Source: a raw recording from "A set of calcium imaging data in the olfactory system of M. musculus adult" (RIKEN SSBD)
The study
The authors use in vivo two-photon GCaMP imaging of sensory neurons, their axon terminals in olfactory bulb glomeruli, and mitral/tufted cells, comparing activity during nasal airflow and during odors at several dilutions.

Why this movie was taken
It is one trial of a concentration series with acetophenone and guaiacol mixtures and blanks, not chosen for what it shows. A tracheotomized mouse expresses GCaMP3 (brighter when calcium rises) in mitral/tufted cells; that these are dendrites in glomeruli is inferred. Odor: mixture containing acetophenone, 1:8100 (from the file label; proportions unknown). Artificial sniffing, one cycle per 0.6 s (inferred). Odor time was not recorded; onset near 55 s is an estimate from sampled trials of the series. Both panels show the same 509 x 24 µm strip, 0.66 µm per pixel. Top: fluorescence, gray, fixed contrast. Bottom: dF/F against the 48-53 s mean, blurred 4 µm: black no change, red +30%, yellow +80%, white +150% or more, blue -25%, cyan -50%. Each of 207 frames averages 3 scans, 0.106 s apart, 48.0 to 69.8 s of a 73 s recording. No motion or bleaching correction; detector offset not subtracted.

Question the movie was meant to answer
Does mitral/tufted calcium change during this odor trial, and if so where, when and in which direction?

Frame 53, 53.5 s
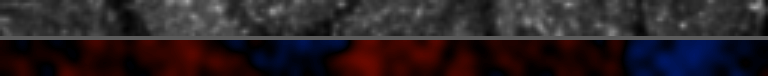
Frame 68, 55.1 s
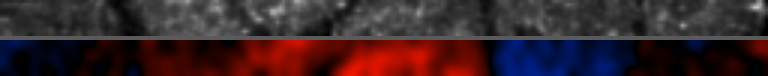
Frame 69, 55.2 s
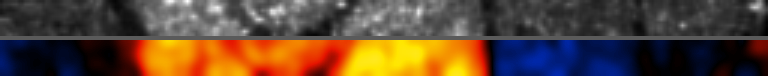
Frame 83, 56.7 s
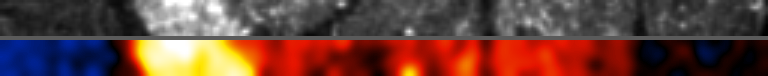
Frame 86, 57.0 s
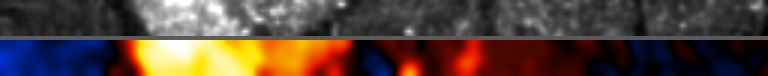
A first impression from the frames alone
Odor shifts sniff phase by glomerulus, and some shifts outlast the response. The notes' traces put the beside-gap glomerulus about half a cycle, and the between one about a third of a cycle, from their pre-odor phases, while the third and far-end ones nearly keep theirs. The blank keeps fixed phases. After the response, the between glomerulus drifts back, but the beside-gap one still peaks with it at 69.8 s instead of opposing it. A lasting phase change after calcium has returned to baseline suggests altered excitation-inhibition timing rather than only a stronger input; that is inference. GCaMP3 kinetics can distort phase during large signals, but less easily in the small late ripple.

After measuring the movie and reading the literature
One glomerulus kept reversed sniff timing after odor
In one odor trial in one mouse, one of six clusters of nerve endings in the brain's smell center went on pulsing at nearly the opposite moment of each artificial sniff for about eight seconds after its odor response began to fall, although its brightness was almost back to normal.

Tests that could not be run come first: no airflow trace, no repeat of this odor and dilution, no varied sniff rate, no focus measure beyond texture. Cause is therefore untested. The evidence is one mouse, four odor trials and one blank.

Mitral and tufted cell dendrites pulse with each sniff even without odor, and neighboring glomeruli pulse at different moments. In the main movie the glomerulus beside the wide gap (B) moved by about half a cycle during odor, the between glomerulus (C) by 0.37, the far-end one by 0.02. C then drifted back to within 0.08. B did not return: against A its phase was still 0.41 cycle away at 67 to 69.8 s, and its correlation with C had gone from -0.89 to +0.90, with mean fluorescence at 0.94 of pre-odor. The blank stayed within 0.062 cycle. E shifted 0.19 during odor, so the others' phases were only partly kept.

Counts limit the claim. B's lasting shift occurs in 1 of 4 odor trials. Across B to F, 6 of 20 odor ROI-trials stay at least 0.15 cycle from their start relative to A, but only 3 of those have near-baseline fluorescence and only 2 are near half a cycle. In the other three odor trials B begins in the opposite phase and returns to it, so B has two baseline patterns. C's shift during odor is the repeatable part: 0.35 to 0.37 cycle in 4 of 4.

Could processing have produced it? The strips are single-plane, averaged over three scans, gray-scaled with gamma. Averaging acts equally on all ROIs and cannot reverse one; undoing gamma makes no difference, and a model of slow saturating GCaMP3 gives at most 0.013 cycle. The excerpt ends before recovery and gives four late cycles. The absolute late phase depends on the assumed clock, so only relative phases are used.

Against the reading: B's texture changed (r = 0.76), so focus or a change of active dendrites is possible; all B pixel groups flip together, and the path is a rotation rather than a simple sign flip, so no two-population mixture is shown. D after acetophenone 1:100 loses about half its shift when light from C is subtracted.

The favored explanation is uneven recovery of airflow-locked drives, with a state switch as main rival; long asynchronous mitral bursts are known. Odor-evoked phase shifts are established (PMC7378796). The likely source paper on phase coding could not be read, so only the lasting, near-baseline shift is offered as possibly new.

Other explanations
1. B switches spontaneously or by state between its two timing patterns, odor being a trigger or coincidence; about 23%. For: baseline phase differs by half a cycle between movies (2 of 5 against 3 of 5); rat mitral cells burst for about 122 s, asynchronously (PMC4254087). Against: change begins at odor onset, the blank is stable, C shifts alike in 4 of 4 odor movies.

2. Sensory input itself re-timed or adapted by odor; about 15%. Terminals were not imaged in the movies opened, so untested. Fatigue alone hardly gives half a cycle.

3. Local focus change or light from neighbors; about 10%. For: B texture r = 0.76; late B phase near C's. For D in Acp100: its late ripple is strongest on the C side and moves from 0.29 to 0.49 when 0.4 of C is subtracted (pre 0.73), leaving about half the shift. Against, for B: ripple dips at the C border and the shift survives subtraction of half of C.

4. GCaMP3 kinetics; about 2%. A forward model with fixed firing phase, saturation or cooperativity, and decay times 0.2-1.5 s (72 settings) gave at most 0.013 cycle. This is a model, not a deconvolution of the data.

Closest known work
Nearest paper opened: PMC7378796 (passages read). Same: mitral and tufted cells lock differently to sniffs, and odor shifts phase, mitral cells using phase advance (citing Fukunaga 2012, Igarashi 2012). Differs: single cells; the passages read describe no shift lasting after odor. What is left as new: one glomerulus clearly, and a second less securely, staying near half a cycle away after mean calcium recovered.

- Iwata et al. 2017, Neuron: not opened, no PMC id found. Title-level match; could already contain this.
- PMC3432043 (passages read): slow membrane oscillations of mitral/tufted cells change with odor and excitability; no post-odor phase in passages read.
- PMC4254087 (passages read): long asynchronous mitral bursts with respiratory locking; not an odor-aftereffect phase study.
- PMC7485133 (passages read): mitral firing that persists after odor, not its sniff phase.
- PMC3610170 (passages read): glomerular calcium modelled sniff by sniff; no lasting phase change in passages read.
- PMC12236928, PMC6397952 (passages read): timing and concentration coding; no match.

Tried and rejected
- Bleed-through from C or gap as sole cause of B's shift: rejected.
- Lateral drift: 0 px. Slow wandering: blank maximum 0.062 cycle.
- GCaMP3 nonlinearity in a forward model: at most 0.013 cycle.
- A small patch driving B: rejected. Two populations inside B: looked for, not found. Pure two-opposite-component mixture: not supported.
- A clock-based late phase as the sole measure: dropped, too sensitive to frequency.
- Cannot be run: true deconvolution against spikes, recorded airflow, varied sniff rate, repeats of the same odor and dilution, z-drift. Mouse2_4 was not available.

